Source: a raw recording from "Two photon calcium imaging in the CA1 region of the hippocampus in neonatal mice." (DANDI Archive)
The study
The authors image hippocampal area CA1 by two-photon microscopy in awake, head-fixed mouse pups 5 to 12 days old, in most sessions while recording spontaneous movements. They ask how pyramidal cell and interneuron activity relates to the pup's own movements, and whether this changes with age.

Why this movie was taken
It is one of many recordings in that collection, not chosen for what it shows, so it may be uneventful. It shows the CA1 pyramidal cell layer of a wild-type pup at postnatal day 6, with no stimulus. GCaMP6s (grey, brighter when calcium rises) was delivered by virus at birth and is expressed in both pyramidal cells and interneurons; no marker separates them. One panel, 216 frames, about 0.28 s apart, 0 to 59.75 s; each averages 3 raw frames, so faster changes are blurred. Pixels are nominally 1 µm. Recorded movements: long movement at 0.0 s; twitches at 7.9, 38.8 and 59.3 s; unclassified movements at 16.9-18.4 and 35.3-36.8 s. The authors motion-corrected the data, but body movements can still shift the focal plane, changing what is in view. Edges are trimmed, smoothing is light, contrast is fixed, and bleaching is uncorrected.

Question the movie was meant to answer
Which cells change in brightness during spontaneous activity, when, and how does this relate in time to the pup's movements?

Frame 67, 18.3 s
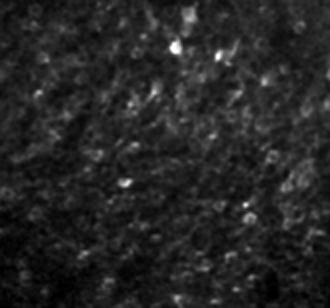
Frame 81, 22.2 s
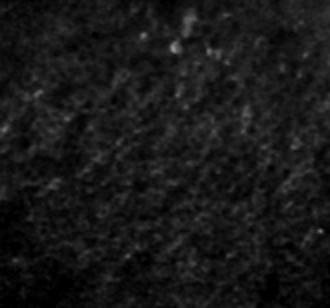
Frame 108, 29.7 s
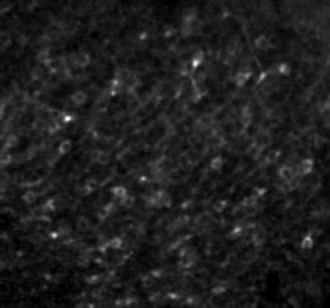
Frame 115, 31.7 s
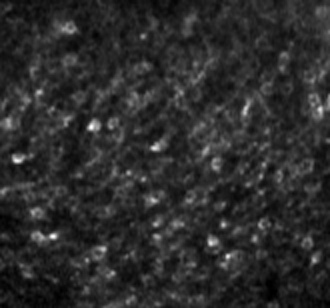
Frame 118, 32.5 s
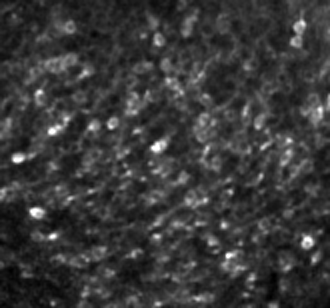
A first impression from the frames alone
One neuron is among the brightest cells after two separate movements but is not seen in the movement-free waves. At 18.3 s, during the 16.9 s movement, a filled soma next to the cluster is among the brightest cells, then fades in place until about 23.9 s. At 59.5-59.8 s, just after the 59.3 s twitch, a filled soma appears at what looks like the same position relative to the cluster. In the displayed frames of the largest movement-free events (31.7-35.0 and 51.1-57.8 s) no comparably bright soma sits there. The notes describe the two appearances separately and do not link them. Inference: this cell may be preferentially driven by movement feedback, whereas most cells join waves about as often as chance predicts. It does not answer every movement (8.3, 36.7 and 39.2 s look negative), and both appearances coincide with possible focal shifts. The slow decay in place after 18.6 s favours calcium for the first.

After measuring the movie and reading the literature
One hippocampal cell bright after two movements
One brain cell in a six-day-old mouse lit up strongly with two of the pup's six movements, but it missed at least three others, probably also lit weakly before a movement, and randomly shifted movement times often produce some cell just as striking.

First, what speaks against the claim. The cell rose strongly with only 2 of 6 recorded movements. When the movement times are shifted, 23-71% of shifts, depending on the window, produce at least one cell as extreme as this one. The decisive test, its trace over the full session, cannot be run here.

The two bright appearances are real and come from one soma in the upper centre of this P6 CA1 field. The increment maps at 18.3 and 59.8 s overlap with r = 0.97 at zero shift, and both times it is the brightest riser of 389 candidates. The first transient decays in place with a time constant near 2.4 s, as expected for GCaMP6s. The second is cut off by the end of the clip. A small focal shift may accompany either movement: texture correlation falls at the first, and 13 of 49 blocks shift locally between the last two frames. Decay in place argues that this does not create the first event.

The absence from waves is only relative. At 33.9-34.5 s, before the next movement, the same outline brightens as a dim copy of its 59.5 s appearance (r = 0.92; 44 units against 211 and 231). A regression that included a neighbour's footprint did not recover this event, so overlap remains possible. At 55 s most light comes from an adjoining spot.

Does the cell prefer movement? It ranks first of 12-13 responders by amplitude contrast. Taken alone its shift probability is 0.035-0.11, but it was picked for being conspicuous among about 390 candidates. Cells with onsets only in movement windows number 8, with 7.9 expected. Latencies differ, about 1 s versus 0.2-0.5 s. In three other movies such cells exceed chance nominally in one, and none can test this cell.

Processing: each frame averages three raw frames, which blurs onset by up to about 0.3 s but cannot create a seconds-long transient at a fixed soma. Imaging one plane can mix overlapping cells, which matters for the weak wave event. Clipping hides the true peaks. Above all, a 60 s excerpt of a 12,500-frame session holds only six movements and ends 0.5 s after the last, so it could by itself produce an apparent selectivity.

Seen: one soma, two large transients and a probable weak one. Untested: cause, cell type, reliability. The source paper, PMC9363116, already tests cells for association with movement, and a caption indicates it plots their proportion. Sensory feedback evoking neonatal hippocampal bursts in about a third of trials is also known. What remains new is one cell's amplitude contrast, which chance explains.

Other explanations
1) Truly movement-preferring cell, driven by feedback: about 12%. For: two largest events coincide with movement and are four to five times its largest wave event. Against: 2 of 6 movements, differing latencies, probable wave activity, field-level chance test.
2) Static bright cell brought into focus: about 5% for both events. Against: no in-plane whole-frame shift; event 1 decays in place; quiet texture correlation was flat at f213-216 (0.62, 0.60, 0.61, 0.60); landmarks (143,36) and (262,42) changed little then. For: at f62-65 texture correlation fell 0.84 to 0.64 and landmark (262,42) rose 24 to 52; at f215-216 frame-to-frame texture fell from 0.88 to 0.83 and 0.81, landmark (187,30) rose 91 to 115, and 13 of 49 blocks shifted locally between f215 and f216, against 0 of 49 between f213 and f214. A small shift with either movement is therefore possible, mixed with real activation. The second event ends with the clip, so its decay is unseen.
3) Two different cells: under 2% (r 0.97, zero shift).
4) Wave brightening is contamination and the soma is silent in waves: about 25%; for: regression; against: shape r 0.92. Even if true it would not rescue selectivity, because the chance tests do not depend on silence alone.
5) Interneuron identity: cannot tell, no marker.

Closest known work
Nearest: PMC9363116 (opened, parts). Same: this dataset, cells associated with movement, tested per cell by circular shift. Differs: proportions over full sessions, not one cell's amplitude with movement versus in waves. Left as new: only that amplitude contrast in 1 cell, which chance accounts for. PMC10217913 (opened, passages): in anaesthetised neonatal rats somatosensory stimulation evokes hippocampal early sharp waves in about 33% of trials; supplies the feedback route, population level only. PMC7438055 (opened, passages): overlap of packed CA1 somata in pups confounds transients. PMC11082381 and PMC6320070 (not opened, search openings only): entorhinal drive of early sharp waves; M1 responses to twitch feedback.

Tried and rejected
First circular ROI suggested a 55 s soma response; most of it belongs to a neighbouring spot. Joint regression gave negative coefficients in the wave and was judged a poor fit, but it is reported as evidence against the weak wave event. First version of the amplitude test was faulty: its rise measure looked ahead and counted frames just before a window as outside it; replaced by a check. The onset screen of a check ignores rises under 40% of a cell's maximum, so it scored this cell as movement-only despite the weak wave event; its count therefore favours the original claim and still equals chance. The 1-of-77 result in a check used a criterion set after seeing the cell and is not used as a test. Registering the same pup's second movie failed. rec_15974690 and rec_15974728 were not opened.

